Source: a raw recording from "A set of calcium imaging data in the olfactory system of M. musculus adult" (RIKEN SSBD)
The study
The authors use in vivo two-photon GCaMP imaging in adult mice to record sensory neuron cell bodies, their axon terminals in glomeruli, and mitral/tufted cell dendrites and cell bodies, comparing activity during nasal airflow and during odors.

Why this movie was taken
It is one of a series testing nasal airflow at different rates (50, 100 and 300 among the listed files) with repeated trials. This is field posterior1, rate 100 (probably mL/min), trial 4. GCaMP (variant and mouse line not recorded) reports calcium in mitral/tufted cell dendrites in glomeruli. Both panels show the same 509 x 509 µm field, 1.99 µm per pixel. Left: fluorescence in gray, fixed contrast, lightly smoothed. Right: dF/F against the 0-9 s mean, 4 µm blur: black no change, red +30%, yellow +80%, white +150% or more, blue -25%, cyan -50%. There are 104 frames, 0.429 s apart, 0.0 to 44.2 s of a 45 s recording, as a 3-frame running mean. Airflow times are not recorded; onset near 13 s is only inferred from sampled trials of the series, and the end is unknown. No motion or bleaching correction; detector offset not subtracted. Sniffs are not resolved, and fast flicker or banding may be aliasing.

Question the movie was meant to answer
Does calcium in mitral/tufted cell dendrites change during nasal airflow at this rate and, if so, where, when and in which direction?

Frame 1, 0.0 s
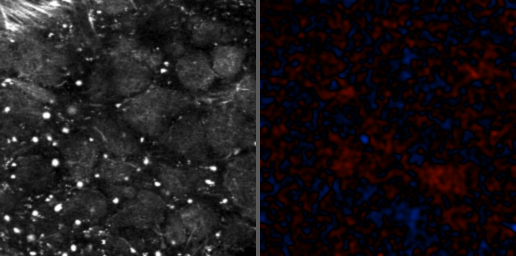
The field is the glomerular layer of the olfactory bulb, where sensory axons sharing one odorant receptor converge on the apical dendritic tufts of mitral and tufted cells. These tufts fill the dim, rounded territories about 60-120 µm across, each a glomerulus, with darker gaps where periglomerular cells and vessels probably lie. Sensory axons release glutamate onto the tufts, while periglomerular and short-axon cells inhibit both the terminals and the tufts, so GCaMP there reports the balance of excitation and inhibition. The small, very bright spots are possibly autofluorescent deposits, and the bright fibres at one corner may be meningeal collagen; neither can be assumed to report calcium.

Many olfactory sensory neurons are known to respond to mechanical force as well as odor, so airflow alone could drive some glomeruli, and lateral inhibition could suppress others. The experiment tests this at one flow rate.

The tufts are now probably at rest, before the inferred airflow onset. Most of the map is fine-grained noise, but one glomerulus-sized patch in the lower half sits slightly above its own baseline mean and a neighbour slightly below, suggesting weak spontaneous or breathing-related fluctuation. Neighbouring glomeruli therefore need not rise and fall together, and later responses must exceed this level.

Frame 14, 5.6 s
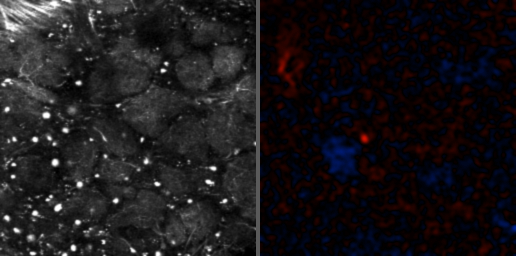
Before the inferred airflow onset, the mitral/tufted dendrites are fluctuating locally, with no shared response across the glomeruli. The patch that stood above its mean at the start has faded within a second. A glomerulus about 70 µm wide, slightly raised at first, falls below its mean by 3.9 s, nearly recovers, then dips again at 5.6 s while its neighbours stay near baseline. Its inputs probably vary with breathing or spontaneous activity, or local inhibition intermittently quiets the tuft; the movie cannot separate these.

In a glomerulus near the fibre-rich corner, a branched process sits below its mean at 2.6-3.9 s, then brightens clearly by 5.6 s. Its branching shape suggests calcium entering one cell's dendrite, perhaps during a spike burst, rather than the whole glomerulus activating. A spot at the end of another thin process also shifts from below to above its mean, more gradually. Slight focal drift could mimic either change, so neither is yet firm evidence of firing.

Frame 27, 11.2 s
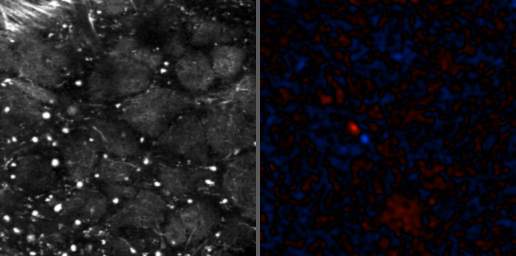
The mitral/tufted tufts are still fluctuating one glomerulus at a time, with no field-wide response before the inferred airflow onset. The glomerulus that dipped at 5.6 s returns to about its mean, or slightly above, by 8.6 s, falls again at 9.4 s and largely recovers by 11.2 s. A glomerulus about 80 µm wide near the field's lower edge goes from slightly below its mean at 8.6-9.4 s to weakly above it at 11.2 s. These out-of-step changes suggest that each glomerulus's sensory drive and local inhibition vary separately, though aliased breathing could contribute.

The branched process fades within a second, compatible with a brief calcium transient. The thin process instead changes along its length: the end that had brightened falls below its mean from 8.6 s, and by 11.2 s the opposite end rises. The field holds its position to within about 0.2 µm, so a sideways shift of the whole tissue does not explain this; movement in depth, or calcium in different stretches of the process, remains possible.

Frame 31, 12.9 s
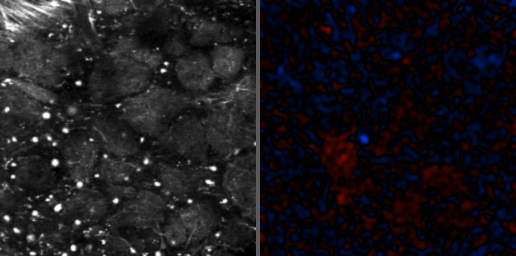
The tuft of one glomerulus, about 70 by 90 µm and beside the thin process, is probably taking up calcium. It is near its mean at 11.6 s, patchily raised by 12.4 s and raised across most of its area at 12.9 s. Because the rise fills a glomerular territory, shared sensory input to many dendrites is more likely than one cell firing. A second glomerulus rises more weakly, while a small bright one far from both sits slightly below its mean, as it did intermittently before.

The timing fits the inferred airflow onset, and the running mean can make a rise appear one frame early. Yet the first rise, about +7%, is only comparable to the spontaneous one near the lower edge, which largely fades by 11.6 s and stays weak. This glomerulus has also dipped repeatedly before, so it fluctuates on its own. Persistence will be the test of an airflow response.

The thin process loses its raised end but keeps its dimmed one, which a simple lengthwise shift would not do; movement in depth remains possible.

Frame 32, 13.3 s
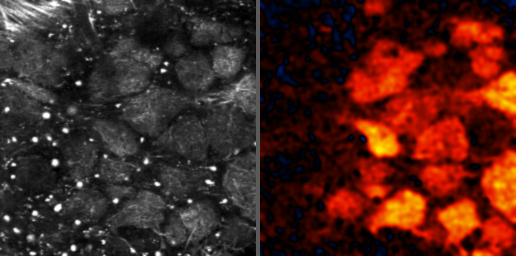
Mitral/tufted dendrites in a dozen or so glomeruli load with calcium almost together, within about one frame of the inferred airflow onset. The rise fills each tuft to its border, commonly +30-60% and near +80% in the strongest, with darker gaps between; the same tufts brighten in place in the raw image, so tissue movement cannot explain it. Synchronous sensory input, amplified among dendrites sharing a glomerulus, is the likely drive. Frame averaging blurs the onset and probably understates its size.

The response is selective. Two glomeruli bordering strong responders stay near their means, as does most of the field's side below the fibre-rich corner, while the small bright glomerulus flips from slightly below its mean to clearly above it. Sensory inputs probably differ in sensitivity to flow, though trace odor or local inhibition could contribute. No glomerulus is clearly suppressed yet.

The tuft that rose at 12.9 s does not join in: it stays at about +7%, as it was a frame earlier, while the tapering glomerulus beside it jumps to about +60%. Its earlier rise was probably spontaneous rather than the first sign of the airflow response.

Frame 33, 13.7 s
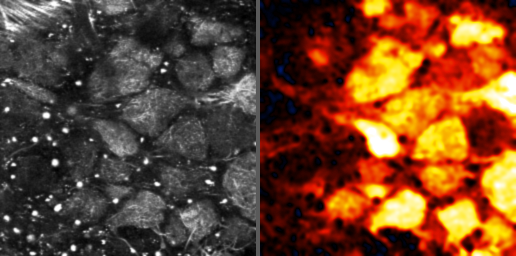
Calcium keeps climbing in nearly all the recruited mitral/tufted tufts. Many gain two- to threefold within one frame, from about +25-60% to +70-130%, and the narrow, tapering central glomerulus reaches about +140%. Under the running mean an instantaneous step would only double over these two frames, so in several tufts calcium is still building after the first moment, though the whole rise takes only about a second. Each tuft brightens throughout while keeping its border, consistent with sensory terminals driving many dendrites of a glomerulus together and the dendrites exciting one another.

Not every glomerulus follows this course. Of the two I called unresponsive, the one beside the small bright glomerulus now rises to about +27%, whereas the other reaches only about +14%. The small bright glomerulus itself climbs from about +27% to +48%, less than its strong far-side neighbours, possibly because inhibition or weaker input limits it. The late riser's delay suggests weaker or slower drive, though out-of-focus light from active neighbours could contribute. Below the fibre-rich corner, only a small patch becomes clearly active, beside a weak rise in a narrow, elongated tuft. No tuft shows clear suppression.

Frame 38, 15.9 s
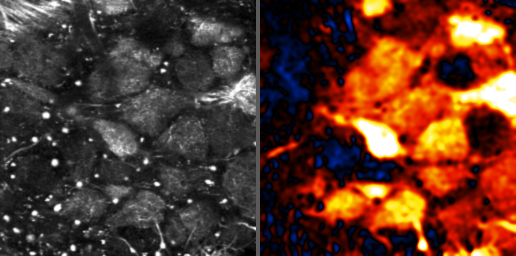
The mitral/tufted tufts peak together at about 14.2-14.6 s, then diverge, so each glomerulus shapes the shared drive differently. The tapering glomerulus and two on the far side stay near or above +150%, although raw fluorescence suggests they are already past peaks above +200%. Other large tufts fall to about +50-70%, and two near the field's margin from about +145% to +25-35%. Receptor adaptation or growing inhibition could explain the fading; either the flow has stopped or sustained drive now reaches fewer glomeruli.

Three weaker responders reverse. The late riser holds about +30-35% until 14.6 s, then slips just below its mean by 15.9 s; the territory directly below the tapering tuft goes from about +46% to -6%, and the elongated tuft beneath the fibre-rich corner from about +21% to -9%. The territory that had risen at 12.9 s also dips, from 14.6 s. Delayed periglomerular or short-axon inhibition would fit, but so would lost drive: with odors, suppressed mitral/tufted calcium nearly always comes with reduced glutamate input [PMC8059884].

A thin process from a lower glomerulus brightens to its bulbous end as the tuft fades, possibly a juxtaglomerular cell. It brightens in place while the field slips sideways by only about 0.3 µm, but a change in depth is not excluded.

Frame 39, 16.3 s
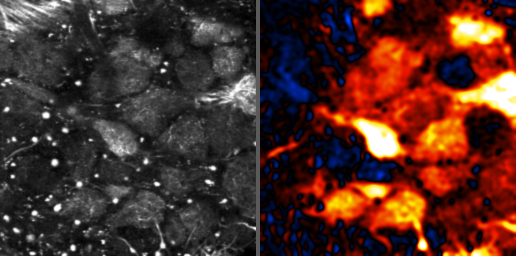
Mitral/tufted tufts are losing calcium at different rates, so the response is narrowing to fewer glomeruli. The large tufts toward the field's far edge, among the strongest at 14.2 s, fall to about +13-20%, and the broad one above the tapering glomerulus drops from about +55% to +35%. Its polygonal neighbour goes from about +70% to +55% and the lower tuft with the bulb-ended process from about +83% to +68%, while that tuft's active neighbour barely changes. A common shutdown with identical calcium clearance should shrink all of them by a similar fraction; persistent input or recurrent dendritic excitation probably sustains some, while adaptation or inhibition quiets others. The tapering and large far-side glomeruli remain at the display ceiling, which hides part of their decline.

The late riser beside the small bright glomerulus stays below its mean, and the unresponsive glomerulus now has patches slightly below. The first fits sustained inhibition or lost input; the second is still too weak to call. Suppression is deeper in the elongated tuft beneath the fibre-rich corner, about -13%. Fine fibres hold their positions over this interval, so a new focal shift is unlikely to explain the fading.

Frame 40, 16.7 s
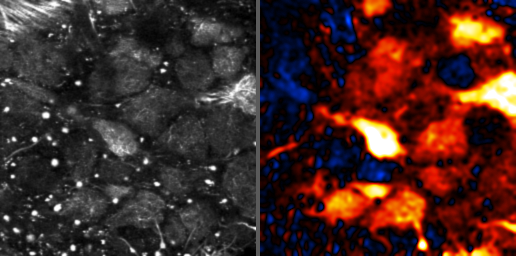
Mitral/tufted tufts continue to lose calcium, and the fading now reaches glomeruli that had been holding on. The polygonal tuft drops from about +54% to +34%, so its persistence was partly a delay. The large tuft between it and the broad one falls close to its mean, except for a short, straight segment still near +30%, possibly one dendrite whose calcium outlasts its neighbours'. The tapering glomerulus leaves the display ceiling along one margin; raw fluorescence suggests it has been declining since about 14.6 s, but by a smaller fraction than the polygonal tuft. The lower tuft with the bulb-ended process falls from about +68% to +52%, while its active neighbour and the large far-side tuft change much less, so unequal input, adaptation or inhibition still fits better than uniform calcium clearance.

The late riser beside the small bright glomerulus is now below its mean more evenly, almost to its border. That supports inhibition or reduced input across the whole tuft, although less stray light from fading neighbours could contribute. The unresponsive glomerulus remains only faintly and patchily lowered.

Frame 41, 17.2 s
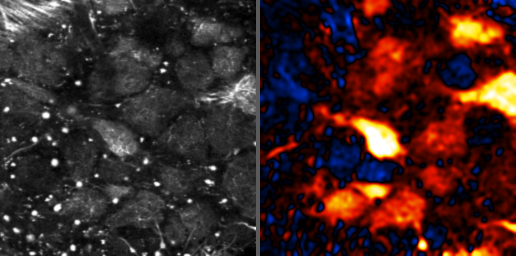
Calcium decline now shows even in the most strongly driven mitral/tufted tufts, so the fading is general. The large far-side glomerulus beside the unresponsive one drops off the display ceiling to roughly +105-140%; raw fluorescence suggests a fairly steady fall from about +210% at 14.6 s, so much of its earlier persistence was the ceiling. The lower tuft with the bulb-ended process falls from about +50% to +36%, and its process dims while the bulb stays bright. The polygonal tuft drops to about +25%, and the straight segment nearby also fades, as expected for a lagging dendrite rather than one still being driven. Waning sensory drive, through adaptation or the end of flow, probably contributes across glomeruli. The tapering tuft, still mostly at the ceiling, is losing calcium too, but more slowly.

The late riser stays about as far below its mean while its bright neighbour fades, which makes lost stray light a less likely explanation than inhibition or reduced input. Below the tapering glomerulus, the dip spreads a little more evenly; the unresponsive glomerulus is still only marginally lowered.

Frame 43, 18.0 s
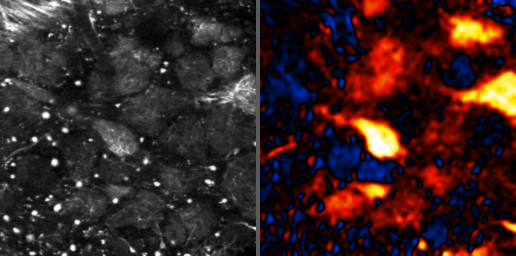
Mitral/tufted tufts with moderate responses are returning toward rest, while the strongest stay loaded with calcium. The polygonal tuft sinks to roughly +15%, and the lower tuft with the bulb-ended process to about +15-20%; the bulb now dims too, after its process, as a compartment clearing calcium more slowly might. The lower tuft's other active neighbour falls from about +50% to +30%, but the tapering and large far-side glomeruli lose little. The broad tuft above the tapering one has stopped declining and fills slightly more evenly at about +25-30%. That pause argues against simple calcium clearance everywhere; renewed or continuing input probably holds it up.

The dip below the tapering glomerulus persists in two adjacent, sharply bordered territories, directly against a strongly active tuft. Lateral inhibition would fit, though reduced sensory input could do the same. The late riser beside the small bright glomerulus becomes patchier and nearer its mean by 18.0 s, perhaps the start of release from suppression.

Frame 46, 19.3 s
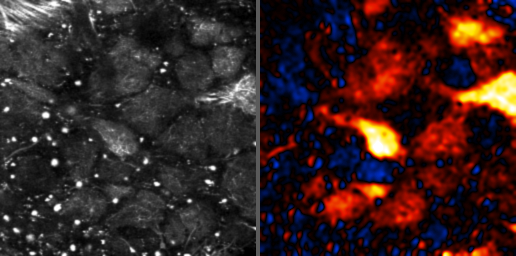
Mitral/tufted tufts that had been returning to rest take up calcium again, so the decline is not simple clearance. The polygonal tuft climbs steadily from about +15% to +25% and fills toward its borders, while the lower tuft that bears the bulb-ended process rises slightly from +15-20%. Renewed sensory input, perhaps with breathing or continuing flow, or waning inhibition could drive this. It is not global: the large tuft between the polygonal and broad ones stays near its mean, a small active patch below the polygonal tuft fades, and the tapering tuft loses a little from its core.

The late riser beside the small bright glomerulus is again evenly below its mean, so the release from suppression I suggested at 18.0 s did not continue. Of the two lowered territories below the tapering tuft, one drifts toward its mean while the other holds, suggesting that inhibition or reduced input is set separately in each. The bulb nearly disappears as its parent tuft rises, so the two are not simply tracking each other.

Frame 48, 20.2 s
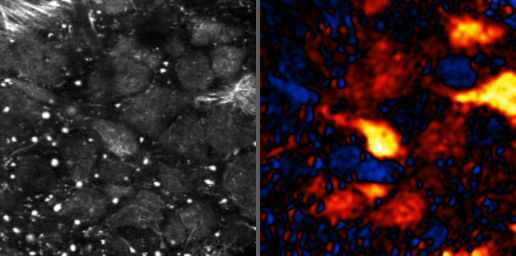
Mitral/tufted tufts lose calcium again, so the rebound at 19.3 s was brief. The polygonal tuft drops steadily from just over +20% to about +13%, the broad tuft above the tapering one weakens, and both strongest tufts lose some of their brightest core. Input that waxes and wanes fits better than a lasting renewal of drive; uneven flow or breathing, possibly aliased here, could set it. The lower tuft with the bulb-ended process holds its level, so this is not uniform dimming.

Suppression meanwhile becomes more coherent. The late riser is lowered across a larger, more even area, and the small bright glomerulus beside it sinks to about its mean. Both territories beside and below the tapering tuft remain lowered, the one directly below it by about 14%, as does the elongated tuft beneath the fibre-rich corner. The large tuft between the polygonal and broad ones slips faintly below its mean. Because the clearest dips hold or grow as excitation wanes, reduced sensory drive or inhibition outlasting its trigger is plausible. The corner fibres keep their brightness and the field its position over this interval, so bleaching or sideways drift is unlikely to add much.

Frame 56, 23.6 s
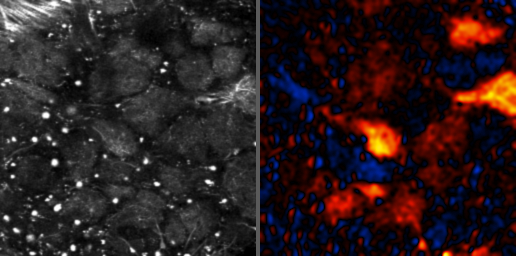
Mitral/tufted tufts go through another cycle of calcium gain and loss, this time ending in a broader decline. After a slight further dip at 20.6 s, the polygonal tuft refills to just over +20% by 21.9-22.3 s, the broad tuft strengthens a little, and the tapering and large far-side tufts climb from about +90% to +110%. That repeats the 19.3 s rebound. In the other three trials at this rate the large far-side tuft also dips and rebounds, with its trough at 19.7-20.6 s, so the input probably waxes and wanes with the stimulus, or with sampling against a regular flow, rather than with free breathing. By 23.6 s these tufts fall together, the strongest to roughly +40-60%. Ending flow or deeper loss of drive could explain this; one trough cannot decide.

The lower tuft with the bulb-ended process runs later, peaking near 22.7 s, and its process and bulb brighten as it fades, as around 15.9 s. Delayed activation of that cell would fit.

The small bright glomerulus slips below its mean at both low points, more clearly at 23.6 s, consistent with inhibition outlasting its weakened excitation or with lost input.

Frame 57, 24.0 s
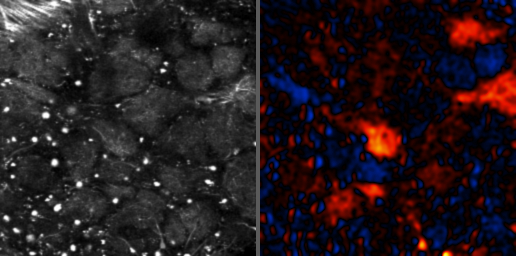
Mitral/tufted tufts are now losing calcium together and faster than in the earlier troughs, which makes the end of airflow more likely than another breathing-like dip. In one frame the large far-side glomerulus falls from about +60% to +30%, and the tapering tuft from about +60% to +43%. The polygonal and broad tufts break into weak patches near their means. The far-side tuft also collapses at this time in the other three trials at this rate, as a timed stimulus would predict. Such a drop is compatible with GCaMP and calcium clearance after sensory drive stops, although sudden strong inhibition could do the same. The fall is still not uniform: the small patch below the polygonal tuft, and the lower tuft's active neighbour, lose little.

The lower tuft with the bulb-ended process nearly empties while its process and bulb brighten further, from about +40% to +55% at the bulb, repeating the lag seen before.

The small bright glomerulus sinks further, and it and the late riser are now lowered almost to their borders. Inhibition outlasting excitation, or lost tonic input, would fit; less stray light from fading neighbours may add to it.

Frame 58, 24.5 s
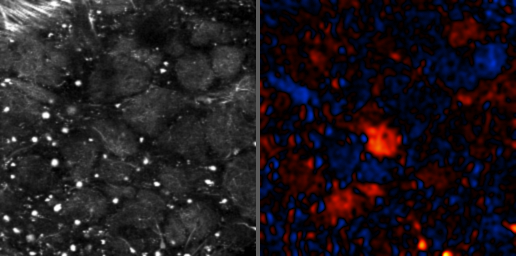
Mitral/tufted tufts on the far side are rapidly emptying of calcium, which strengthens the case for an abrupt loss of sensory drive. The large far-side glomerulus falls from about +28% to +6%, and the one beyond the small bright glomerulus from about +28% to +9%. The three-frame mean would turn a sudden stop into this kind of steady multi-frame fall, so the drive may have ended more sharply than it appears.

Other tufts do not follow. The tapering tuft slips only from about +43% to +33%, and the lower tuft's active neighbour holds near +17%; recurrent dendritic excitation, residual input or slower calcium clearance may sustain them.

The polygonal tuft now falls diffusely just below its mean, a weak undershoot that inhibition outlasting excitation could explain. The small bright glomerulus stays lowered by about 11%, deepest in its core, and the elongated tuft beneath the fibre-rich corner by about 14%, while the territory directly below the tapering tuft eases toward its mean, so suppression is lifting unevenly. The bulb remains raised.

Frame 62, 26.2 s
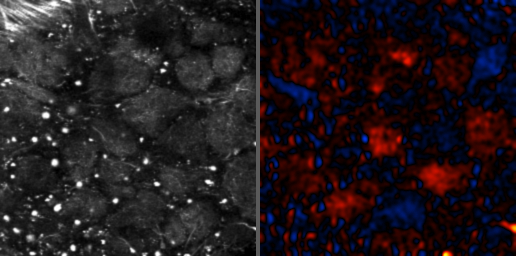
Mitral/tufted tufts are now separating into individual courses, as expected if a strong shared drive has ended and each glomerulus's own input and inhibition dominate again. The tapering tuft keeps losing calcium, from about +33% to +17%, and the large far-side one empties to just below its mean. Its neighbour, which barely answered the onset, now does the opposite: it rises across its area from 24.9 s and holds about +7-8% through 26.2 s. That looks like a response to the end of the drive, from release of inhibition or returning breathing-related input. The small tuft below the polygonal one climbs steadily to about +20%.

The late riser changes sign, from below its mean at 24.5 s to about +5% across its area by 26.2 s, and both dips beside and below the tapering tuft largely fade. Release from inhibition or recovery of sensory input would fit. The lifting is uneven, because the small bright glomerulus and the elongated tuft beneath the fibre-rich corner stay lowered.

The lower tuft with the bulb-ended process goes the other way, sinking below its mean from 24.9 s as its bulb fades. Delayed inhibition following its late activation is a plausible cause.

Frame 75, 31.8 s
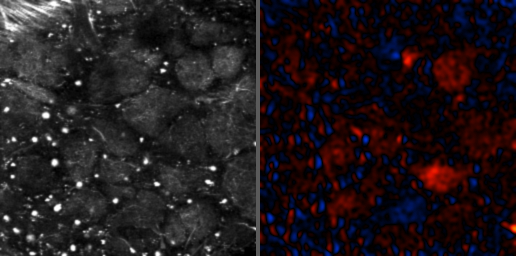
With the shared drive gone, the mitral/tufted tufts no longer move together, and the strong responders drift back toward baseline. The tapering tuft fades from about +17% to +7%, and the lower tuft's active neighbour follows. The slow tails suggest residual input or lingering dendritic calcium.

Tufts that were weak or suppressed during the drive are instead raised. The glomerulus that barely answered the onset peaks near +10% at 27.0-27.5 s, then weakens; the branched tuft beneath the fibre-rich corner does the same. The territory that dipped beside the tapering tuft turns positive, to about +8% by 27.0 s, and the late riser reaches about +11% at 27.9 s and holds near there. Weak rises in the first and last of these follow in all four trials at this rate, so they are probably tied to the end of the drive: rebound after inhibition, or renewed sensory input, would fit. The small tuft below the polygonal one falls to about +5% by 28.8 s, then refills to about +24% at 31.3 s, which looks more like fluctuating input than a tail.

Suppression lifts unevenly: the small bright glomerulus nears its mean and the elongated tuft regains it by 27.5 s, while the lower tuft with the bulb-ended process stays below until a shrinking patch remains. Inhibition or lost input may last longer there.

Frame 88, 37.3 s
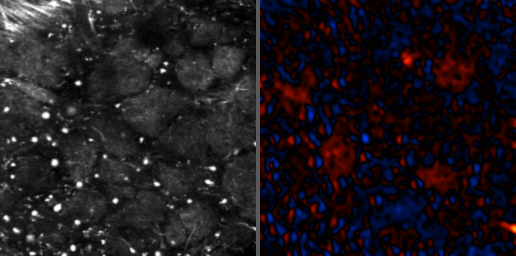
Mitral/tufted tufts are again active independently, now in brief, repeated events rather than a decaying airflow response. The small tuft below the polygonal one empties from about +20% to near its mean by 32.6-33.5 s, returns to about +13% at 34.3-34.8 s, empties again by 35.6 s and peaks near +18% at 36.5 s. Bursts of sensory input, perhaps breathing-linked and aliased, would fit. The late riser fades to about +4% by 33.9-34.8 s and recovers to about +11% at 36.5 s, so the two are only partly in step; its rise now looks less like a steady rebound.

Below the fibre-rich corner, a tuft brightens along its branches at 33.5 s and fades within about 2 s, while the territory beside the tapering tuft that was suppressed during the drive holds about +9-13%.

The lower tuft's depressed patch does not keep shrinking as I described: it spreads at 34.3 s and persists, so lasting inhibition or lost input remains possible. Thin fibres flare separately. Paired light-dark edges on the bright spots reveal a sideways offset of just under 1 µm from baseline, but it is nearly constant here, so brief calcium entry or movement in depth explains the flares better.

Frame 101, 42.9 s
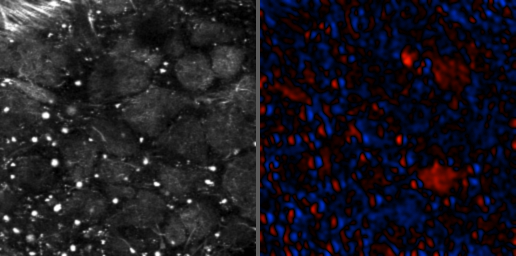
Mitral/tufted tufts keep showing separate, recurring calcium events, with no return of the shared airflow drive. The small tuft below the polygonal one empties to near its mean by 37.8 s, stays low through 41.2 s, then refills to its borders at about +14% by 42.9 s. This longer pause makes its events irregular as sampled, so bursts of sensory input or intermittent local inhibition fit better than a slow response tail; aliased breathing remains possible.

The late riser stays near +5-9%, weakening to about +2% at 39.9 s before recovering, so it again follows its own course. The once-suppressed territory beside the tapering tuft holds about +7-9% until 39.9 s, fades by 41.2 s, flickers back weakly at 42.1 s and is at its mean by 42.9 s.

The lower tuft's suppression persists but is shallow, about -5%, and diffuse. Paired edges on the bright spots show a lasting displacement of about 1 µm, so drift could explain that weak deficit, but not the brief, tuft-filling rises; bleaching is less likely, because the corner fibres keep their brightness.

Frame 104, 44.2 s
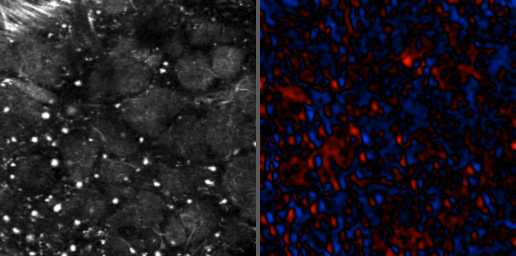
Mitral/tufted tufts are trading activity among themselves as the recording ends, still without a shared drive. The small tuft below the polygonal one holds about +13% at 43.3 s, then empties to its mean by 44.2 s, a fall compatible with GCaMP and calcium clearance after a brief input burst. The late riser fades alongside it into scattered strands, while the once-suppressed territory beside the tapering tuft refills to about +6% and a patch at the lower edge rises weakly. Opposite changes at one moment point to separate inputs or local inhibition.

The lower tuft's deficit largely lifts by 44.2 s although the displaced edges on the bright spots persist, so fixed drift or bleaching explains it less well than I suggested; waning inhibition or returning input is likelier.

Overall, the tufts gave a fast, selective, mostly excitatory response near the inferred airflow onset, with sparse suppression during it, a collapse at about 23.6-24.5 s and weak rises afterward in a few tufts that had responded little or been suppressed. Without recorded flow times the link to airflow remains inferential.

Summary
Each glomerulus combines sensory axons sharing one receptor with mitral/tufted dendrites; local interneurons inhibit both. Before about 12.9 s, the dendrites fluctuated weakly, one glomerulus at a time. At 13.3 s a dozen or so tufts gained calcium almost together, peaking at 14.2-14.6 s, the strongest beyond the +150% display ceiling (probably above +200% from raw fluorescence). Each filled to its border, so shared sensory input, probably amplified between dendrites, is the likely drive. The tufts then diverged. Moderate responders sank toward rest by 18.0 s, while the tapering and large far-side tufts stayed above +100%. Three weak responders reversed to below baseline by 15.9 s: the late riser, the territory directly below the tapering tuft and the elongated tuft beneath the fibre-rich corner. Partial rebounds came at 19.3 s and 21.9-22.3 s, before a fast collapse at 23.6-24.5 s, probably as drive ended. From 24.9 s a few tufts that had responded little or been suppressed rose weakly, by about 5-11%. Later events were independent, and by 44.2 s most tufts were near baseline.

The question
Yes, within the limits of the missing flow record. Dendritic calcium clearly changed, mainly upward, from 13.3 s; the 13.7 s frame shows glomerulus-filling rises in the raw image as well, which drift cannot explain. The response was selective: one glomerulus beside the strong far-side tuft reached only about +20%, and most tissue below the fibre-rich corner stayed quiet. Sparse decreases of about 5-14% appear at 18.0 s below the tapering tuft, in the late riser and in the elongated corner tuft, and at 24.5 s in the small bright glomerulus. Most activation had gone by 24.5 s. The other three trials at this rate show the same onset, the same far-side collapse and decreases in the same three tufts, whereas pre-onset fluctuations do not line up between trials, so the response is locked to the stimulus. Single trials at 50 and 300 share the onset; at 50 the activity faded sooner and at 300 several tufts stayed active longer, but one trial each does not establish rate dependence. Without flow times or an odor-free check, airflow rather than trace odor as the cause is still inferred. In other work airflow alone drives about half of glomeruli at the sensory axons and about 80% at mitral-cell dendrites (reviewed in PMC13116878).

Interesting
1. The late riser rose to +30-36%, then fell below baseline by 15.9 s while neighbours stayed active, and does so in every trial checked. Delayed lateral inhibition could sharpen the glomerular map, but strong lateral inhibition is scarce in the mouse bulb [PMC6367436], and suppressed mitral/tufted calcium usually mirrors reduced glutamate input [PMC8059884]. The reversal is firm, its cause is not. Imaging glutamate and dendritic calcium together, with local GABA receptor block, would separate these.

2. Glomeruli held calcium for very different times: at 18.0 s the polygonal tuft was near +15%, the tapering one near +140%. The display ceiling hid part of the strong tufts' decline, but the difference in duration remains. Receptor adaptation or recurrent excitation could set it. Repeated trials across flow rates, with terminal imaging, would test whether it is inherited from the sensory axons.

3. The glomerulus that barely answered the onset rose to about +10% after the drive ended, and similar rises follow in the other trials at this rate. It may be rebound or returning breathing-related input. The rise is small but repeatable; recording breathing would help decide.

4. A bulb-ended process twice brightened as its parent tuft faded, near 15.9 s and 23.6-24.0 s. It may be a juxtaglomerular cell activated late. The second brightening recurs in the other three trials, which makes a chance focal shift unlikely, but stimulus-locked movement in depth is not excluded; fast volumetric imaging with a calcium-insensitive marker would decide.

